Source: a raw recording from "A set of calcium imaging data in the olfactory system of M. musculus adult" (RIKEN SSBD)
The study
In vivo two-photon GCaMP imaging of sensory neuron cell bodies, their axon terminals in olfactory bulb glomeruli, and mitral/tufted cells, comparing activity during nasal airflow and during odors at several dilutions.

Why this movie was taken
It is one recording of many in an airflow and odor series, not chosen for what it shows. A living, tracheotomized adult mouse expresses the calcium indicator GCaMP3 in mitral/tufted cells; that these are dendrites in glomeruli is inferred. The odor, octylamine 1:100, is inferred from the file label. Exposure lasts 12 s; onset near 55 s is inferred, not recorded. Artificial sniffing is inferred at one cycle per 0.6 s; no sniff trace is included. Both panels show the same 509 x 24 µm strip, 0.66 µm per pixel. Top: fluorescence (gray). Bottom: dF/F against the 48-53 s mean; black no change, red to yellow to white increases, blue to cyan decreases. The 264 frames, 0.106 s apart, each average 3 scans and cover 48.0-75.9 s of an 81 s recording. The dF/F is blurred by 4 µm, without detector offset subtraction. Motion and bleaching are uncorrected, so movement or focus shifts can mimic signal changes.

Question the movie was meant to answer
Does fluorescence in the strip change around the odor exposure or with the sniff cycle, and if so where, when and in which direction?

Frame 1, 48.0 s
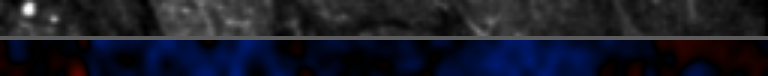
The strip probably crosses several olfactory bulb glomeruli, where mitral and tufted cells spread their apical dendritic tufts. From other work, olfactory sensory neurons sharing one receptor type converge on a glomerulus and release glutamate onto these tufts. Depolarization then lets calcium in through voltage-gated channels and NMDA receptors, and GCaMP3 brightens, while periglomerular and other local interneurons can inhibit the same dendrites. Airflow alone can drive some sensory neurons, partly through their mechanical sensitivity, so artificial sniffing may give the tufts a rhythmic input before any odor arrives. The experiment asks whether octylamine adds excitation, suppresses the dendrites or alters that rhythm, and in which glomeruli.

The dendrites are now in their pre-odor state. Two broad regions of moderate fluorescence, crossed by thin processes and separated by dimmer tissue, are probably neighboring tufts; the compact, very bright spots near one end could be a labelled soma or thick dendrites. Both broad regions sit slightly below their own 48–53 s mean, while patches near the ends sit slightly above it. This could be a low-calcium phase of the sniff cycle, but noise or a small focus shift would look the same, and one frame cannot show a rhythm.

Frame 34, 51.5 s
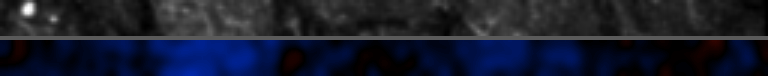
Mitral/tufted dendrites in the two broad regions are already following the artificial sniffs, before any odor. Their calcium signal rises and falls once every 0.60 s, swinging by about 20% peak to trough in the brighter region and about 13% in the other, around steady means. The second region peaks about 30 ms later, and the end with the bright spots carries a fainter version, about 6%. The tissue between the two regions and the far end show little or no such rhythm.

The period matches the inferred sniff, so airflow probably drives these tufts through sensory glutamate. In other work, mitral and tufted cells lock to the sniff without odor (PMC7378796), and airflow excites sensory axons in about half of glomeruli (PMC13116878). The selectivity fits receptor-specific mechanical sensitivity, though traces of background odor could contribute. A brain movement should not spare the neighboring tissue and bright spots. By 51.5 s both regions are simply in a low phase of this cycle, not under sustained inhibition.

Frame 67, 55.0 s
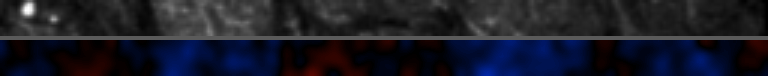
The airflow-driven tufts keep pulsing with each sniff up to the inferred odor onset, and none has begun a sustained response by 55.0 s. The brighter region still swings by about 19% every 0.60 s around nearly the same mean, and the second by about 12% while its mean slides down a few percent after about 53 s. Each therefore passes alternately above and below its pre-odor mean, and at 55.0 s both are on the falling side of a cycle. The end with the bright spots keeps its faint rhythm, whereas the tissue between the regions and the far end remain almost flat.

This is the state that octylamine will act on: some glomeruli have a tonic, rhythmic input that can be raised, lowered or retimed, and others are nearly silent. The small slide in the second region could be slow adaptation to airflow or slight focus drift. If odor has just arrived, receptor transduction and calcium entry may still lie ahead.

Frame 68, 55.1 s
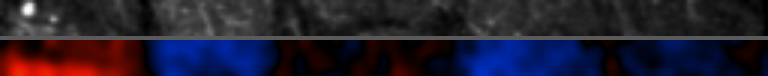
Mitral/tufted dendrites at the end containing the bright spots have probably begun a strong calcium rise. Between consecutive frames, fluorescence there goes from near its pre-odor mean to about 12% above it, roughly twice the highest point of its previous sniff cycles. The rise spans about 95 µm, roughly a glomerulus's width, and stops at the border of the neighboring broad region, suggesting a third tuft. It looks strongest along one edge largely because that edge is scanned last while the signal climbs; the compact spots show little fractional change.

The two broad regions lie about 11% below their means, which is where the trough of their airflow rhythm falls, so this dimming is not yet suppression. Near the inferred onset, the selective rise fits octylamine-driven glutamate release onto one glomerulus's dendrites, carried in by the first odor-laden sniff. Since transduction takes time, odor probably arrived somewhat before this frame. The rise must still persist or repeat.

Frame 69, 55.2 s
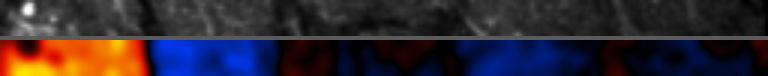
The mitral/tufted dendrites of the end tuft are now strongly excited: their calcium signal climbs from about 12% to 50% above its mean in 0.1 s and fills nearly the whole tuft. The diffuse tissue and fine processes brighten in the fluorescence itself, and the part next to the neighboring region has caught up. Such tuft-wide recruitment fits shared sensory glutamate input, probably reinforced by dendritic spikes and coupling among sister cells, as known from other work. GCaMP3 lags calcium, so entry began earlier. The preceding dozen sniffs of air moved this tuft by only about 6%, so airflow alone is an unlikely cause.

The core of the brightest spot rises by less than 10%; it may be an inactive cell, or near detector saturation. The rise stops sharply at the neighbor, which should now be climbing with its sniff cycle but instead keeps falling, to about 16% below its mean. Suppression has therefore probably begun there, within 0.1 s of the end tuft's excitation.

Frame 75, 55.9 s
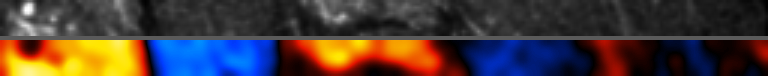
A second glomerular tuft has now been recruited, while the first pulses with the sniff. The mitral/tufted dendrites of the end tuft peak near 55.4 s, at about 90% above their mean, sag to about 64% at 55.7 s and rise again by 55.9 s. What I first took for dim intervening tissue contains a tuft about 90 µm wide. Its processes step up by about 20% from 55.4 s, hold level, then climb sharply at 55.9 s. Renewed rises about one 0.6 s sniff after the first fit glutamate arriving with each odor-laden inhalation.

The second tuft's lag of about 0.2 s could reflect weaker receptor affinity or slower sensory recruitment. The broad region between them falls smoothly to about a third below its mean and misses the sniff peak due near 55.4 s, so it loses its airflow response as well as its tonic calcium. Reduced sensory glutamate or interneuron inhibition could do this. Its fall begins before the second tuft responds, so that tuft cannot have started it.

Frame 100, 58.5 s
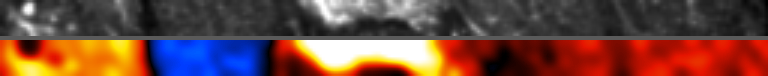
The odor response has separated into tufts with different time courses. Mitral/tufted dendrites in the second tuft climb steeply to a strong plateau by 56.3 s. The dF/F is saturated there, but the fluorescence peaks near 56.8 s and then sags slightly, with small ripples, so sensory glutamate keeps calcium entry high. This large response weakens my suggestion that its lag meant lower receptor affinity. The end tuft keeps pulsing once per sniff, by about 25%, on a raised level; its peaks shrink after 57 s, perhaps through receptor adaptation, weaker transmitter release or growing inhibition.

The region between them stays about a third below its mean with almost no sniff rhythm, recovering only slightly by 58.5 s. The other broad region keeps its rhythm throughout: its mean dips, then turns upward from about 57.6 s. The far end, previously almost flat, begins a slow rise from about 57 s. Slow sensory recruitment or release from inhibition could explain this; out-of-focus signal is less likely to spare the suppressed tuft.

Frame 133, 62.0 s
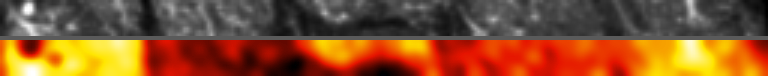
The tufts are changing roles while octylamine is presumably still present. The second tuft's mitral/tufted dendrites decline steadily from about 58.5 s and are only moderately elevated by 62.0 s, so their plateau was transient. Falling glutamate release is one explanation, and in other work habituation of glomerular responses was traced to adaptation of the sensory neurons (PMC4585128). The end tuft does not tire in this way: its dendrites still swing by about 30% with every sniff.

The suppressed tuft recovers over the same seconds, crossing its pre-odor mean near 60.4 s. Its sniff rhythm returns too, at about half its pre-odor size, but peaks roughly 0.1 s later in the cycle, whereas the other broad region shifts far less. Octylamine therefore changes the timing as well as the level of its input. Release from inhibition or recovering sensory drive could do this.

At the far end, the late rise strengthens across a zone about 95 µm wide, strongest along one thick process, and now pulses with the sniff. It is probably a separate, slowly recruited tuft.

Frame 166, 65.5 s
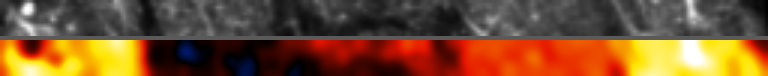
Excitation is now shifting toward the slow tufts while octylamine is presumably still present, and every tuft pulses with the sniff. The second tuft's mitral/tufted dendrites fall to a weak residue by about 63.2 s, completing a transient response. The far-end tuft strengthens until about 64 s and holds near twice its pre-odor fluorescence. The broad region beside it builds pulse by pulse: its mean climbs past 40% and its swing grows to about 22%, larger than in plain air, so octylamine adds to its airflow response. The end tuft swings by about 34%, so odor delivery has not failed.

The pulses come in order within each cycle: the end tuft peaks first, the broad region about 50 ms later, the recovered tuft about 80 ms later, and the second and far-end tufts nearly half a cycle later. Such timing differences could carry odor information, although GCaMP3 kinetics shape them too.

The recovered tuft overshoots its mean by about 12% until 64.5 s, then slides back close to it. With the second tuft now quiet, its inhibition probably did not control this neighbor.

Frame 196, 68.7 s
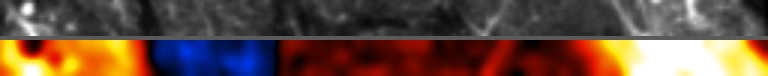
The tufts switch state together between 67.0 and 67.7 s, about 12 s or twenty sniffs after the response began, as expected if octylamine has stopped arriving. The broad region beside the far-end tuft gives one last strong pulse near 66.9 s and then decays close to its pre-odor mean, fitting lost glutamate input followed by GCaMP3 decay. The second tuft has a small last pulse at 67.1 s and collapses to a weak residue.

The far-end tuft instead steps up and loses its pulses, an offset response perhaps released from inhibition. The formerly suppressed tuft drops about 17% below its mean. The end tuft's pulses shrink to less than half, yet it stays well above baseline, so its tonic excitation outlasts the sniff-locked drive. In awake mice, mitral/tufted offset patterns tended to invert odor-period patterns (PMC13066794); only some tufts here do so.

Repeat trials of this strip show the same switch, shifted with the sniff phase, which argues against a focus shift. A straight branch crossing the dimmed region brightens over these seconds in the repeats as well, so it is probably an active dendrite with its own time course.

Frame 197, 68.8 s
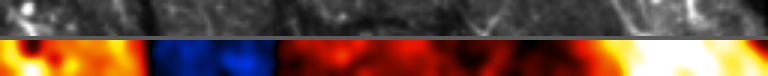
Mitral/tufted dendrites in the second tuft are probably being re-excited, after the collapse I described to a weak residue. In one frame, about 0.1 s, their calcium signal rises from weak to modest across nearly the whole tuft, starting sharply at the suppressed neighbor's border and fading toward the broad region on the other side. Such fast, tuft-wide recruitment fits a burst of sensory glutamate from one sniff, carried either by octylamine lingering in the nose after its inferred end or by airflow alone. The rise is far smaller than the early plateau, perhaps because receptors are adapted or little odor remains.

The end and far-end tufts stay strongly active, the suppressed tuft stays below its mean, and the broad region, including its straight branch, slips slightly lower in places. This selectivity argues against a uniform focus shift. One frame cannot establish a sniff-locked pulse, so the rise must persist or repeat to count as more than flicker.

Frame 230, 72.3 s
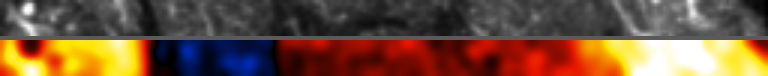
The second tuft's re-excitation is a train of sniff pulses, not the single burst I proposed. Its mitral/tufted dendrites peak near 68.9, 69.5 and 70.1 s, at up to about 48% above their mean, and the following pulses fade to a weak residue by 72.3 s. A renewed glutamate input that follows each inhalation and then wanes fits this, perhaps because receptors recover from adaptation while some octylamine remains.

The broad region near the far end stops falling and returns to a modest elevation by about 71 s, with pulses of about 8% at nearly its pre-odor timing. Its straight branch fades gradually between 68.5 and 70 s, so its calcium is probably falling. The suppressed tuft partly recovers to about 10% below its mean; its pulses are small, about 5%, and peak nearly 0.2 s later in the cycle than before odor.

The end tuft climbs from about 55% to 80% above its mean while its pulses almost vanish, and the far-end tuft stays near display saturation. Their lasting excitation no longer follows the sniffs, so it fits a tonic drive, such as octylamine held in the mucus, or recurrent dendritic excitation.

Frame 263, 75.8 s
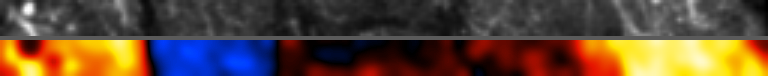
The mitral/tufted tufts are losing calcium signal, but only partly, almost 9 s after the inferred odor offset. The end tuft drifts from about 80% to 65% above its mean, mostly after 75 s, with almost no sniff pulses. The far-end tuft falls from about 130% to 105% and largely comes out of display saturation. Waning glutamate input as octylamine clears would fit. The second tuft settles within a few percent of its pre-odor mean, patchily below it, so its re-excitation has ended.

The broad region beside the far-end tuft keeps a modest elevation and still pulses by about 8% every 0.6 s, near its pre-odor timing, so artificial sniffing and its airflow response continue. The suppressed tuft sinks gradually from about 9% to 17% below its mean, with small late pulses superimposed; its apparent step near 75 s is partly a low phase of that rhythm. With the second tuft near baseline, inhibition from that neighbor looks still less likely. Lost tonic sensory drive could be responsible: in other work, suppressive calcium responses in these cells usually came with suppressed glutamate input (PMC8059884). Bleaching could add to the slow decline.

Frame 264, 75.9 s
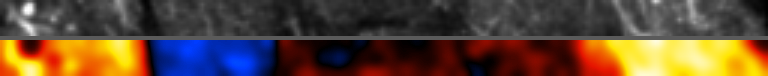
The mitral/tufted tufts hold the same pattern over this last 0.1 s. The end and far-end tufts stay strongly active, the suppressed tuft stays nearly 20% below its mean, the second tuft is close to its mean, and the broad region beside the far-end tuft is modestly raised. The suppressed tuft's dimming eases slightly, which fits the upturn of its small sniff rhythm as well as flicker.

The recording ends before the tufts return to their pre-odor state. From the inferred odor onset, then, neighboring tufts diverged into excitation and suppression with different time courses. Sniff-locked activity ran alongside: it was present in two tufts before odor, was lost, retimed or enlarged by octylamine in different tufts, and still persists in the broad region. The end and far-end tufts remain excited with almost no sniff pulses, so an elevated tuft is not necessarily following each breath of air.

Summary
Mitral and tufted cells probably spread their apical tufts through several glomeruli here. From other work, sensory neurons sharing a receptor excite each tuft with glutamate, interneurons inhibit it, and GCaMP3 reports the calcium that follows.

Before odor, two tufts already pulsed once per 0.60 s sniff, by about 20% and 12%, while others were nearly silent, fitting airflow-driven input. At 55.1–55.2 s the end tuft's calcium rose sharply. A second tuft followed from 55.4 s, reached a plateau by 56.3 s and declined from about 58.5 s. The airflow-driven tuft between them fell by about a third, lost its rhythm, recovered past its mean near 60.4 s with pulses about 0.1 s later in the cycle, then slid back to it. The other airflow-driven tuft gained larger pulses, and a far-end tuft rose slowly from about 57 s.

About 12 s after the response began, the tufts switched together: most fell, the far-end tuft stepped up, and the end tuft stayed raised with shrinking pulses. The second tuft was re-excited from 68.8 s to about 72 s. The end and far-end tufts were still active at 75.9 s.

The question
Yes. Fluorescence follows the sniff cycle: two tufts oscillate at 0.60 s before odor, and during the second half of exposure all five tufts do, with the end tuft swinging by over 30%. Fluorescence also changes around the inferred exposure, by tuft. The end tuft increases from 55.1 s, the second transiently from 55.4 s, the far-end tuft from about 57 s, and the broad region beside it from about 57.6 s until 67 s. The middle tuft decreases from 55.2 s until about 60 s and again after 67 s. Three repeat trials show the same changes in the same places. In them, onset and offset shift together with the sniff phase, and measured sideways drift is under 0.4 µm, so focus or movement is an unlikely cause. All of these trials used octylamine, so attribution to the odor, rather than to a valve or flow change, still rests on inferred timing. No sniff trace confirms the phase.

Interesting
1. Octylamine abolishes one tuft's airflow rhythm for about 3 s, then the rhythm returns about 0.1 s later in the cycle, and nearly 0.2 s later after odor. The neighboring airflow-driven tuft shifts far less, so the sniff itself did not drift. Changed sensory input timing or local inhibition could cause this. I am confident of the shift, not its cause. Image sensory terminals and tufts together, with a recorded sniff trace and GABA receptors blocked locally.

2. Excitation outlasts the inferred odor end by almost 9 s in the end and far-end tufts, but almost without sniff pulses. Odor held in the mucus or recurrent dendritic excitation could sustain it better than airflow. I am fairly sure of the persistence, which recurs in every repeat. Measure odor in the nose and stop airflow after odor.

3. The suppressed tuft begins to fall with the end tuft's rise, before the second tuft responds, and falls again while that tuft is quiet. Reduced sensory glutamate or inhibition from elsewhere is therefore likelier than inhibition by the second tuft. In other work, suppressive calcium responses in these cells usually came with suppressed glutamate input (PMC8059884). Confidence in the source is low. Image a glutamate sensor alongside calcium.

